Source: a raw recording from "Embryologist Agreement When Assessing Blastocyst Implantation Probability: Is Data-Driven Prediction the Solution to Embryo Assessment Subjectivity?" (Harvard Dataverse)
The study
Embryologists and a data-driven model graded these time-lapse videos of human IVF embryos for implantation probability, and three embryologists also gave standard morphology scores. The work concerns agreement between assessors. There are no treatment or control groups; this embryo's grades and outcome are not given.

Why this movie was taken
It is one recording of many, collected as material for grading and not chosen for a particular event. It shows one living embryo in a round microwell of a time-lapse incubator (EmbryoScope-type, inferred). Grey is label-free transmitted light at one focal plane, with no fluorescent marker; the large ring is the well wall. There are 476 frames about 15 min apart, from 0.8 to 119.6 h on the instrument's clock (zero inferred to be insemination): frame 100 = 25.6 h, 200 = 50.6 h, 300 = 75.6 h, 400 = 100.3 h. No stimulus is recorded; insemination method, culture conditions and pixel size are unknown. Frames were resampled from 636, so some repeat; a later stretch to 140.6 h without the embryo in view was cut. The video is compressed and shrunk, with corner labels blanked and no registration. Abrupt whole-field changes in position, focus or brightness are probably from the instrument or dish handling.

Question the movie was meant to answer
How does this embryo's appearance change over about five days in culture, and when do visible changes occur?

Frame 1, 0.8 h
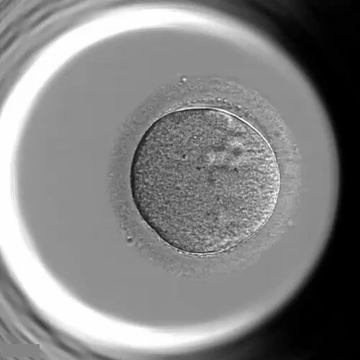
The system is a single human egg at the very start of development, living off maternal stores of mRNA, protein and mitochondria. Its cytoplasm fills one large cell, enclosed by the zona pellucida, the glycoprotein coat that binds sperm and later holds the dividing cells together. In human embryos generally, sperm-triggered calcium oscillations release the egg from metaphase II, a second polar body is expelled, and two pronuclei form and then break down before first cleavage at about a day. Divisions without growth follow, with major genome activation around the four- to eight-cell stage, then compaction and blastocyst formation by about day five. The recording asks whether and when this embryo passes those steps.

At 0.8 h the egg is one round, undivided cell with finely granular cytoplasm and an intact membrane pressed close to the zona, leaving almost no perivitelline space. No pronuclei are visible, as expected this early, and no polar body is clear in this focal plane, so neither maturity nor fertilization can be confirmed. An uneven, paler patch off-centre probably reflects clustered or displaced organelles. The zona carries few attached cells, so the cumulus has been stripped; that this early would fit sperm injection, but the method is unrecorded.

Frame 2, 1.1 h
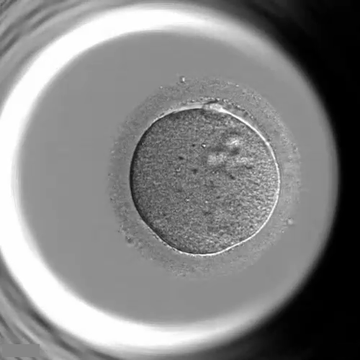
The egg is probably a mature metaphase II oocyte still in the opening phase of activation: a small, flattened body now sits between its membrane and the zona, at the upper edge near the pale cytoplasmic patch. This is most likely the first polar body, the discarded product of meiosis I, which would support the maturity that could not be judged at 0.8 h. The egg's rim contrast changed around its whole edge at the same time, so a focus shift or slight rotation could have revealed a body already there. A second polar body being expelled is less likely, since in other human eggs that usually takes a few hours after sperm entry. A fragment is also possible.

The pale patch now resolves into a few separate areas and the dark inclusions lie differently, but cytoplasmic movement cannot be told from a new focal plane. The egg remains one cell with no visible pronuclei, so fertilization is still unproven.

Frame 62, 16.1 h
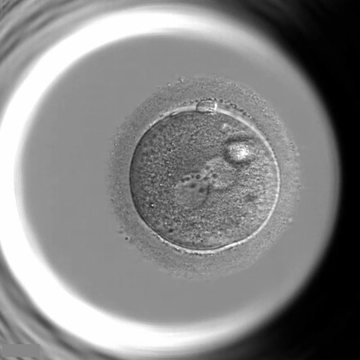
The egg has been activated and is now a zygote: two pronuclei have formed and met, which settles the fertilization question left open earlier and most likely represents one maternal and one paternal genome. A faint round nucleus is first suggested at 6.1 h and is distinct by 8.6 h. Two lie side by side by 11.1 h, then both enlarge as they presumably import protein and replicate DNA.

In human zygotes generally, microtubules from the sperm centrosome and dynein draw pronuclei together. Here the joined pair moves toward the cell centre and its axis tilts between 13.6 and 16.1 h. The dark nucleolar precursor bodies, scattered at 11.1 h, now gather mostly near the shared border; elsewhere, such clustering accompanies chromatin gathering before mitosis.

The pale areas have consolidated into one rounded body beside a pronucleus, possibly a vacuole or smooth-ER aggregate. The presumed polar body looks larger between 2.6 and 6.1 h, as the perivitelline space beside it opens, and at 10.1–12.1 h it appears as two bodies side by side, one sharply rounded and one granular. A second polar body was therefore probably expelled next to the first, as expected after meiosis II, although one body breaking up is possible and only one outline is clear at 16.1 h.

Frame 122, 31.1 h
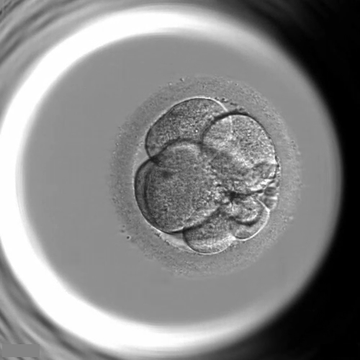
The zygote has completed its first mitosis and most of its second round, splitting stored cytoplasm without growth. Both pronuclei disappear between 17.6 and 18.1 h, so their envelopes have broken down, releasing the chromosomes to the spindle. Cytokinesis follows within a single quarter-hour, giving two large blastomeres by 19.8 h, early but plausible for a human zygote.

Over the next hour or so the blastomeres shed a cluster of anucleate-looking fragments on the side that held the pale body, which is no longer distinct. Unstable cortical actin after cytokinesis could cause this; a link to that body is a guess. The presumed polar body can no longer be told from the fragments. One blastomere then begins to furrow at 21.3 h, looks almost divided at 21.6–21.8 h, and smooths back into a single large cell by about 22.3 h. In other embryos, blastomere fusion or failed cytokinesis is called reverse cleavage (PMC9356443). Because only one nucleus is later clear in this cell, a passing cortical constriction is as likely.

Interphase nuclei return, one clear at 23.6 h and one in each cell at 26.1 h, speckled with probable nucleolar precursors, though micronuclei cannot be excluded. They vanish by 28.3 h, consistent with mitotic entry, and both blastomeres divide between about 29.3 and 29.8 h. By 31.1 h four large blastomeres overlap, one seen mainly as a crescent behind another. A fifth, smaller body beside the fragments could be a cell or a large fragment.

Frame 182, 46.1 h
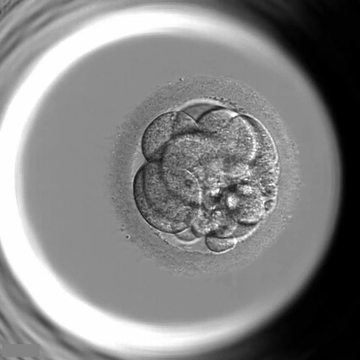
The embryo has passed from a quiet interphase-like period into a third round of cleavage. From 31.1 to 38.6 h the large blastomeres hardly change, probably replicating DNA and preparing for mitosis, although no nuclei are clear enough to confirm it. Several cells then divide within a short window: by 41.1 h the largest blastomere has given way to smaller overlapping cells, and by 43.6 h the upper one has too. That is about 10 h after the second round, somewhat early for human embryos. Roughly six to eight blastomeres now overlap, but one focal plane prevents a firm count.

Fragmentation increased with this round. The small cell of uncertain identity beside the fragments has shrunk or broken up, and debris now fills much of that side, so cytoplasm has probably been lost from blastomeres. Little changes from 43.6 to 46.1 h, suggesting a new pause. The small ring-shaped inclusion in one cell could be a nucleolus or vacuole. Boundaries remain distinct, so compaction has not begun.

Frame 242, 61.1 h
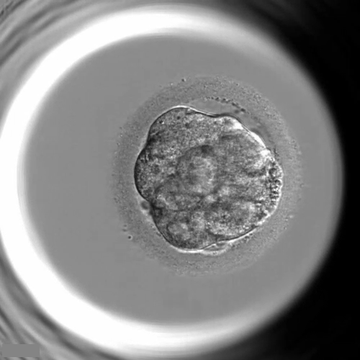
The embryo has compacted into an early morula, after a false start interrupted by division. The blastomeres stay quiet to 51.1 h, then flatten against one another by 53.6 h, their borders fading in a first, partial compaction. By 56.1 h more numerous, smaller cells stand apart again, consistent with a fourth cleavage round: cells entering mitosis round up and loosen their contacts.

Adhesion then returns and goes further. By 58.6 h the cell mass pulls away from part of the zona, and by 61.1 h most borders have merged within one lobed outline. In human embryos, rising actomyosin tension at outer cell surfaces drives compaction, with E-cadherin holding contacts together; that probably applies here. About 61 h is early, since compaction usually comes on day 3 to 4.

The fragments are now mostly indistinct, perhaps engulfed or hidden, though small bodies remain at the edge. No cavity is visible, and cell number cannot be counted.

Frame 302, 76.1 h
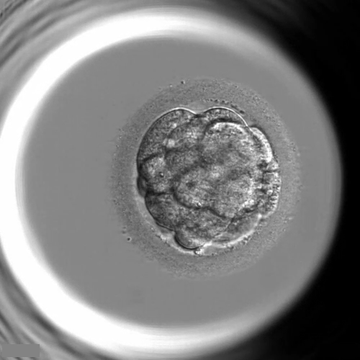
The embryo is not holding a stable morula state: adhesion and division keep reshaping it, so the compaction I described at 61.1 h was partial and reversible. By 63.6 h separate cells bulge out again beside a broad, smooth territory on one side. That could be one large blastomere or several tightly joined cells.

At 66.1 h this territory holds a sharply rimmed sphere, probably a fluid vacuole rather than a nucleus. It is smaller at 68.6 h and absent by 71.1 h, so it did not become a lasting cavity. At 68.6 h the territory forms a crescent around a rounded, nearly borderless central mass, suggesting renewed compaction with some cells and fragments left outside. One outer lobe pushes into the perivitelline space at 71.1 h and is drawn back by 73.6 h, probably through shifting cortical tension.

By 76.1 h smaller cells with clear borders are back, consistent with another division round plus loosened contacts. No blastocoel is visible, and fragments remain at one edge.

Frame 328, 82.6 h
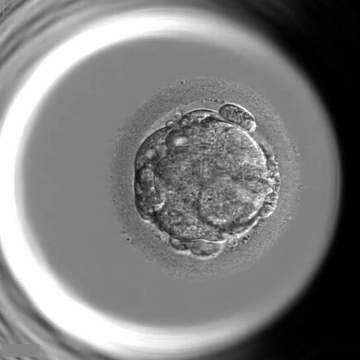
The embryo is compacting again, this time more completely, and is sorting its material into a cohesive morula and an excluded rim. Between 76.1 and 79.3 h the blastomeres flatten together and most of their borders fade. By 80.3 h a sharp, smooth contour bounds a rounded central mass, and it largely holds to 82.6 h, though a curved cell border remains inside. This fits spreading cell contacts and rising outer-surface tension.

Some material does not join. A crescent of cytoplasm stays outside on one flank. A granular body flattened beneath the zona at 76–77 h separates into a sharply bounded oval by 79.3 h, and clear blebs appear at the opposite edge from 78.3 h. These could be excluded cells or anucleate fragments; in other human embryos, excluded cells are often chromosomally abnormal, which cannot be tested here.

A rounded lucent body becomes distinct near the crescent by 82.6 h. It is probably a vacuole; an early cavity is possible, but no established blastocoel is visible.

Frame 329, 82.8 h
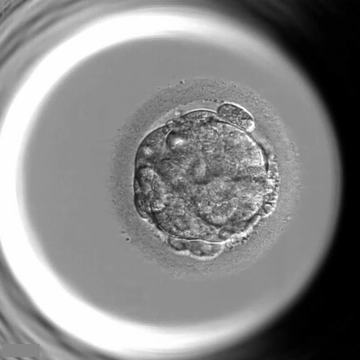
The morula holds its compacted form over this quarter-hour, with no new division, cavity or expulsion of cells. The smooth contour around the central mass persists. The oval body beneath the zona and the clear blebs at the opposite edge also keep their places outside it, so the excluded material is at least briefly stable rather than being drawn back in.

The lucent body near the flank crescent remains about the same size. That fits a vacuole, and it gives no sign yet of the sustained fluid gain expected of a growing blastocoel, though the interval is too short to exclude one. Inside the mass, the curved cell border is now clear mainly along its lower part, and the edge between mass and crescent is less distinct. Continued flattening of cell contacts could do this, but the whole field brightened at the same step, so a small optical or focal change is as likely.

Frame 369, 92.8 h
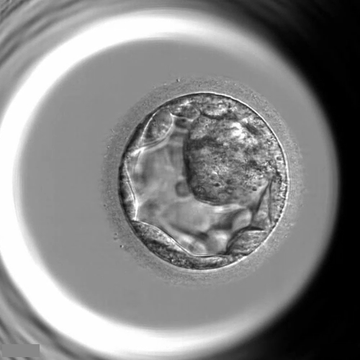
The embryo has become a blastocyst: its outer cells now act as a sealed, pumping epithelium, the trophectoderm, around a fluid-filled blastocoel. A slit on one flank at 84.6 h is unclear at 86.1 h as cells bulge, then a definite cavity opens there by 87.8 h. It grows modestly to 89.6 h, then quickly, so that by 92.8 h the embryo fills the zona and has begun to widen and thin it. In mammalian embryos, Na⁺/K⁺-ATPase drives ions inward and water follows while tight junctions limit leakage, so faster filling probably reflects a better seal.

Flank cells stretch into thin sheets, while a cohesive mass at the opposite side becomes smooth-edged, probably the inner cell mass with some overlying trophectoderm. The flank crescent I called excluded was probably future trophectoderm. The oval body shrinks by 89.6 h and is indistinct by 91.1 h, either flattened against the zona or incorporated. Cavitation is somewhat early for human embryos, despite the earlier fragmentation.

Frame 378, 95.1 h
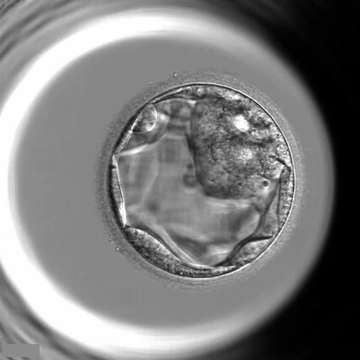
The blastocyst is expanding steadily under its own fluid pressure, and the trophectoderm is holding its seal, with no collapse. The space inside the zona widens by about a tenth in diameter, roughly a third in volume if near-spherical, while the zona visibly thins. That is far too much for rotation or focus, and it fits continued ion pumping with water following. Volume is being gained as fluid, so existing trophectoderm must spread to cover more surface: bulges along the cavity floor flatten, and cells meet at taut, angular corners where junctions probably bear tension.

The presumed inner cell mass stays cohesive but changes from a rounded protrusion to a broader mound against its wall, probably drawn outward with the expanding shell. A flank cell shows a sharply rounded outline by 94.8–95.1 h, perhaps mitotic rounding or just an overlapping border; no division is visible. The small sphere on the mass's cavity face persists, possibly a bleb, and a dark droplet, perhaps lipid or cell debris, becomes distinct near its edge from 93.6 h.

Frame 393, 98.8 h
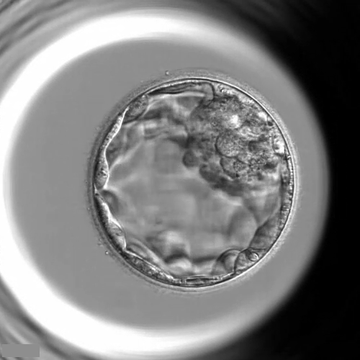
The blastocyst loses fluid once, reseals and outgrows its earlier size, while the trophectoderm is probably adding cells. Expansion continues to 96.1 h, then diameter falls about 7–9% within half an hour, roughly a fifth to a quarter of the volume if near-spherical. The trophectoderm stays against the zona, so this is a partial collapse rather than a wide retraction. Refilling begins by 96.8 h, the lost size is regained by about 98.3 h, and the net gain by 98.8 h is about 7% in diameter, with further zona thinning.

The leak coincides with cell rounding. Along the flank opposite the inner cell mass, a stretched cell swells inward by 95.8 h and rounds up at 96.1 h, just before the fall. Two rounded bodies sit side by side there at 96.6–96.8 h, then flatten by 97.6–98.8 h. Near the cavity floor another cell bulges at 96.8 h, gains an internal border by 97.6 h and resembles a pair by 98.8 h. Rounding, splitting and re-spreading fit mitosis, though no chromosomes are visible. In mouse blastocysts, mitotic rounding can loosen junctions, so one of these divisions may have opened the leak, although shrinkage itself also makes stretched cells bulge.

The presumed inner cell mass loses its smooth cavity face and shows rounded cell outlines by 98.8 h, from loosened contacts, rearrangement or a different focal plane. Its attached sphere persists.

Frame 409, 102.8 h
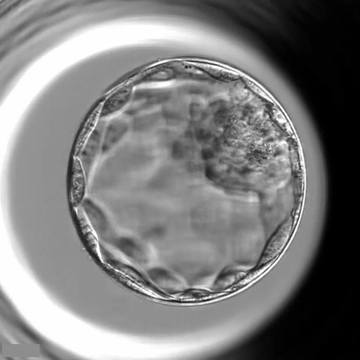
The blastocyst has entered sustained expansion, with trophectoderm pumping outpacing leakage throughout: it enlarges with no stall or collapse. Its diameter gains roughly 17%, about 60% in volume if near-spherical. The zona, still a distinct coat at 98.8 h, is stretched to a thin line by 102.8 h, but no breach or hatching is visible.

Trophectoderm cells accommodate this by spreading. The presumed daughter pair near the cavity floor flattens into low lenses, while flank cells keep thicker bodies, probably around their nuclei, joined by thin edges. Taut lines between cells suggest that junctions carry tension.

The presumed inner cell mass regains a smoother outline by 100.1 h, so the rounded contours at 98.8 h did not mark lasting dispersal. A round body comes into view on its cavity side at 100.8 h, becomes dark-centred with a bright rim by 101.1 h and lasts until 102.1 h, with darker neighbours beside it by 101.3–101.8 h; all are indistinct by 102.3 h. Staying for over an hour fits rounded or dying cells or debris, and cells crossing the focal plane remain possible. The attached sphere can no longer be followed confidently.

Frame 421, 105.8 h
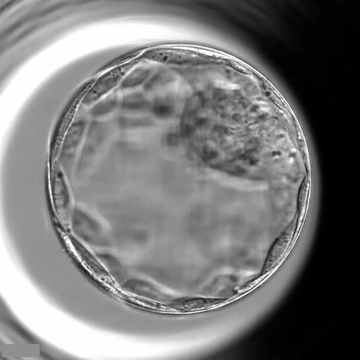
The blastocyst is still in sustained expansion: the trophectoderm keeps pumping fluid inward without detectable collapse, adding about 10% in diameter, or roughly 30% in volume if near-spherical. The zona is now a very thin line closely backed by trophectoderm, with no breach or hatching.

Polygonal cell outlines appear from 104.3 h in the cavity roof beside the inner cell mass, where a long, smooth edge lay before. New divisions could do this, but so could spreading or tilting that brings existing trophectoderm into focus. A dark sphere is distinct there at 103.3 h, with others nearby by 103.8 h; mitotic rounding is possible, but no division can be followed.

One rounded body stays near the cavity face of the inner cell mass throughout, longer than mitotic rounding would usually last, so it is more likely a loosely attached or dying cell, or a fragment. The mass itself regains a compact, rounded border by 105.8 h, probably through renewed cell cohesion, although a focal change could contribute.

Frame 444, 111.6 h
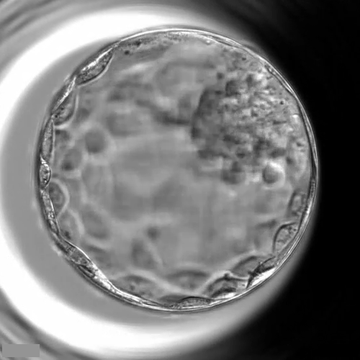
The blastocyst again loses fluid, reseals and expands past its earlier size. Growth first falters: after reaching a new peak at 106.6 h the embryo slips back about 2% in diameter by 107.1 h, recovers by 107.8 h and slips about 2% again at 108.1 h. Between 108.6 and 108.8 h its diameter then drops sharply, ending about 11% below the 107.8 h size, a volume loss of roughly 30% if near-spherical. The trophectoderm stays close to the zona, which visibly thickens as it recoils, so this is a partial collapse rather than a wide retraction from the coat. In mouse blastocysts, high tension and mitotic rounding can open junctions; brief leaks like that are likely here, small ones that resealed at once and then a larger one, though active contraction could contribute.

Recovery takes longer: size is nearly regained by 110.6 h and exceeded by 111.6 h, so pumping and sealing survived. Trophectoderm cells bulge inward as the shell shrinks and remain smaller-looking and more numerous in outline after re-expansion, which fits added divisions or incomplete flattening.

The presumed inner cell mass stays attached but its cavity face becomes knobbly from 109.6 h, with a lucent sphere distinct at its edge by 111.6 h, perhaps a loosened cell, bleb or vacuole. No zona breach is visible.

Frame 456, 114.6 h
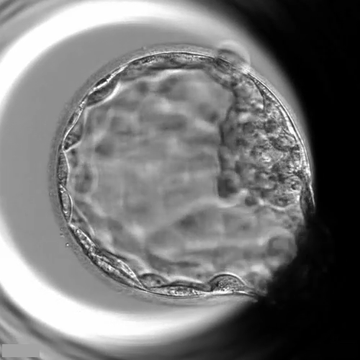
The blastocyst collapses, re-expands and begins hatching. Within one quarter-hour, by 111.8 h, its diameter has dropped about 40%, roughly 80% of its volume if near-spherical, far more than in the earlier leak. The trophectoderm pulls off the zona, angular where thin strands still tie it to material stuck beneath the coat; by 112.1 h most of those strands have slackened or parted and the embryo is rounder. The zona recoils smaller and thicker and looks distorted and open on the inner cell mass side. Rupture of the overstretched zona may have triggered the collapse, or junction failure or outside handling may have; the order is not resolved.

The epithelium reseals quickly: regrowth is visible by 112.3 h, and about 90% of the former diameter is back by 114.6 h. Refilling pushes trophectoderm out through the wide gap, slightly at 114.1 h and clearly from 114.3 h. A clear bleb also lies outside the zona from 113.1 h.

Retraction exposes rounded cells or fragments stranded beneath the zona, so some excluded material probably stayed flattened there rather than being incorporated. The inner cell mass, rounded in collapse, spreads into a mound along the re-expanding wall.

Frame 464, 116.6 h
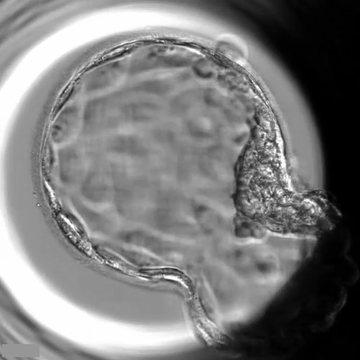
The blastocyst is hatching in earnest. Trophectoderm pumping continues, but the new volume now goes out through the zona gap, the path of least resistance, rather than stretching the coat. The part still inside barely changes in width, while the part outside grows into a broad second lobe. Emergence is fastest between 114.8 and 115.3 h, continues to 116.3 h, then slows. The wall opposite the inner cell mass's edge of the gap bends outward into a waist, where the zona rim probably restrains the spreading epithelium. Trophectoderm cells that bulged inward at 114.6 h mostly flatten, which fits rising tension, and no collapse occurs.

The presumed inner cell mass is carried along. Its mound narrows to a wedge by 115.3 h, and granular tissue continues from it around the zona edge by 115.8 h, forming an elbow by 116.3 h. The outer arm may be inner cell mass or only its covering polar trophectoderm. The two parts remain continuous, so no splitting is seen. The clear bleb outside the zona persists.

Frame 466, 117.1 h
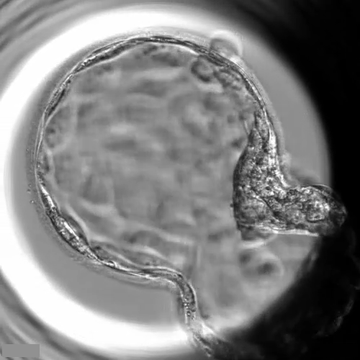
Hatching continues more gently, with tissue still passing out through the zona gap. The granular arm outside lengthens by roughly a third beyond the zona edge, while the wedge inside thins at its upper end and the zona-enclosed part stays about the same width or narrows slightly. The cavity remains open and the trophectoderm taut, so fluid pressure is still holding, with no collapse. The embryo also shifts slightly away from the well wall on its hatching side; the emerging lobe may be pushing against that wall, though this is a guess.

At the elbow, an oblique border becomes distinct within the granular tissue, faint at 116.8 h and clearer by 117.1 h, separating a smooth, rounded mass facing the cavity from the arm. This could divide inner cell mass from polar trophectoderm, which would favour the arm being mostly covering epithelium, but a fold or focus change could also reveal it. The two parts remain attached, with no sign of splitting.

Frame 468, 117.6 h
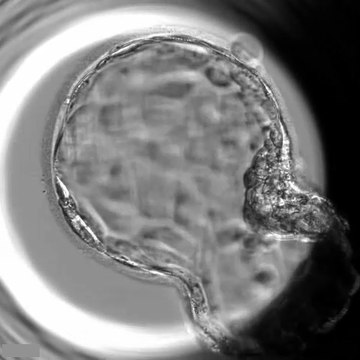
The blastocyst stays inflated and partly hatched, while the presumed inner cell mass loosens or rearranges at its surface. Its cavity face is smooth at 117.1 h, begins to bulge at 117.3 h and shows several rounded lobes by 117.6 h, with small round cells distinct at its tapered upper end. Weaker cell contacts, cortical rounding or mitosis could do this; no division can be followed, and some of the change may be a new focal plane.

The oblique border I used to separate inner cell mass from polar trophectoderm is lost by 117.6 h, so it was probably a fold or a focal effect, and the arm's identity stays open.

The zona-enclosed part keeps its width as it moves back toward the hatching side, which weakens my guess that the lobe was pushing it off the wall. The arm looks shorter and more tilted, probably compressed or turned rather than withdrawn. No collapse or clear further emergence is seen.

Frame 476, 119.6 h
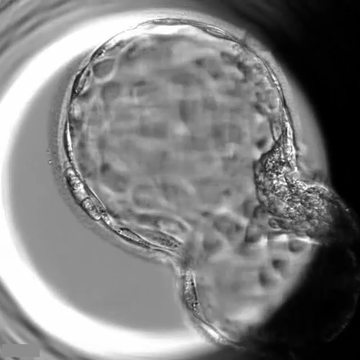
The blastocyst ends the recording inflated and only partly hatched, with no collapse, so the trophectoderm is still holding its seal. The zona-enclosed part narrows only slightly, by about 2–3% in diameter, the waist at the gap persists and the cavity stays open. Fluid passing on into the emerging lobe or a slow leak could account for so small a loss, as could tilting. The outer wall just beyond the waist becomes more rounded by 119.3 h, so the lobe may still be filling slightly, but much of it is hidden in shadow and partly outside the frame, and whether total volume is still rising cannot be told.

The presumed inner cell mass becomes smoother and slimmer on its cavity side by 118.3–118.8 h, so the lobes at 117.6 h did not mark lasting dispersal. A rounded body beside its lower edge at 119.3 h is less distinct by 119.6 h; a loosened cell or overlying trophectoderm is possible.

More trophectoderm outlines and dark, rounded cell bodies appear at 119.3 h, when the embryo also shifts and the outside bleb disappears from view. Tilting or refocusing therefore probably explains much of this, rather than a burst of divisions. Complete hatching is not seen.

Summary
A human egg becomes a blastocyst by dividing its stored cytoplasm, joining the cells together, and then pumping fluid behind a sealed epithelium. Two pronuclei are side by side by 11.1 h and gone by 18.1 h. Cleavage gives two cells by 19.8 h, one of which furrows and smooths out again around 21.3–22.3 h. Four large cells and a smaller body are present by 31.1 h and roughly six to eight cells by 43.6 h, with fragments shed along the way. Blastomeres flatten at 53.6 h, separate at 56.1 h, and compact, loosen and recompact until a smoother morula forms by 80.3–82.6 h.

A definite cavity opens by 87.8 h, and a blastocyst with a presumed inner cell mass fills the zona by 92.8 h. The trophectoderm probably divides as well as stretches while the zona thins. Expansion is interrupted by partial collapses at 96.6 h and 108.8 h, each followed by recovery, then by a much deeper collapse at 111.8 h. The epithelium reseals within hours, and refilling drives trophectoderm through a zona gap from 114.1 h. At 119.6 h the embryo is inflated but only partly hatched.

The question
The movie answers this clearly for the main stages and partly for finer events. The embryo changes from one granular cell (0.8 h) to a lobed early morula (61.1 h), an expanding blastocyst (95.1 h), a large thin-walled blastocyst with many trophectoderm outlines (111.6 h), and a two-lobed hatching one (119.6 h). Pronuclei (11.1 h), first cleavage (19.8 h), cavity opening (87.8 h) and deep collapse (111.8 h) are the clearest landmarks.

Exact cell counts, later divisions, inner cell mass limits and the moment of zona rupture stay unresolved in one unlabelled focal plane. Several late surface changes coincide with tilting or refocusing. One embryo without a known outcome says nothing about implantation.

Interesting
First, compaction was repeatedly reversed between 53.6 and 80.3 h, with smaller cells reappearing at 56.1 and 76.1 h. Mitotic rounding may temporarily overcome adhesion. I am fairly confident of the reversals, less so of the cause. Live imaging of chromatin and cortical myosin in donated research embryos could test whether each loosening accompanies division.

Second, the blastocyst lost fluid repeatedly. Its diameter fell about 7–9% at 96.6 h, just as flank cells rounded up, about 11% at 108.8 h after two slips of about 2%, and about 40% within a quarter-hour at 111.8 h. Contractions are generally attributed to fluid leaving through weak tight junctions (PMC6993166), which fits the partial collapses. The deep one coincided with an apparently opened, recoiling zona and preceded hatching. Pressure may have ruptured the coat, or leakage or handling, including deliberate zona opening, may have come first. The association is clear, the order unknown. Handling logs, faster imaging and pressure measurements would help.

Third, granular tissue straddles the zona gap from 115.8 h to the end. If inner cell mass is included, the gap could constrain or divide it; polar trophectoderm alone would carry less such risk. In mouse embryos hatching in a figure of eight, inner cell mass can lie both inside the zona and in the outside part (PMC5383253). Its continuity here is clear, its identity uncertain. NANOG, GATA6 and GATA3 staining with three-dimensional imaging of similar research embryos could distinguish these.

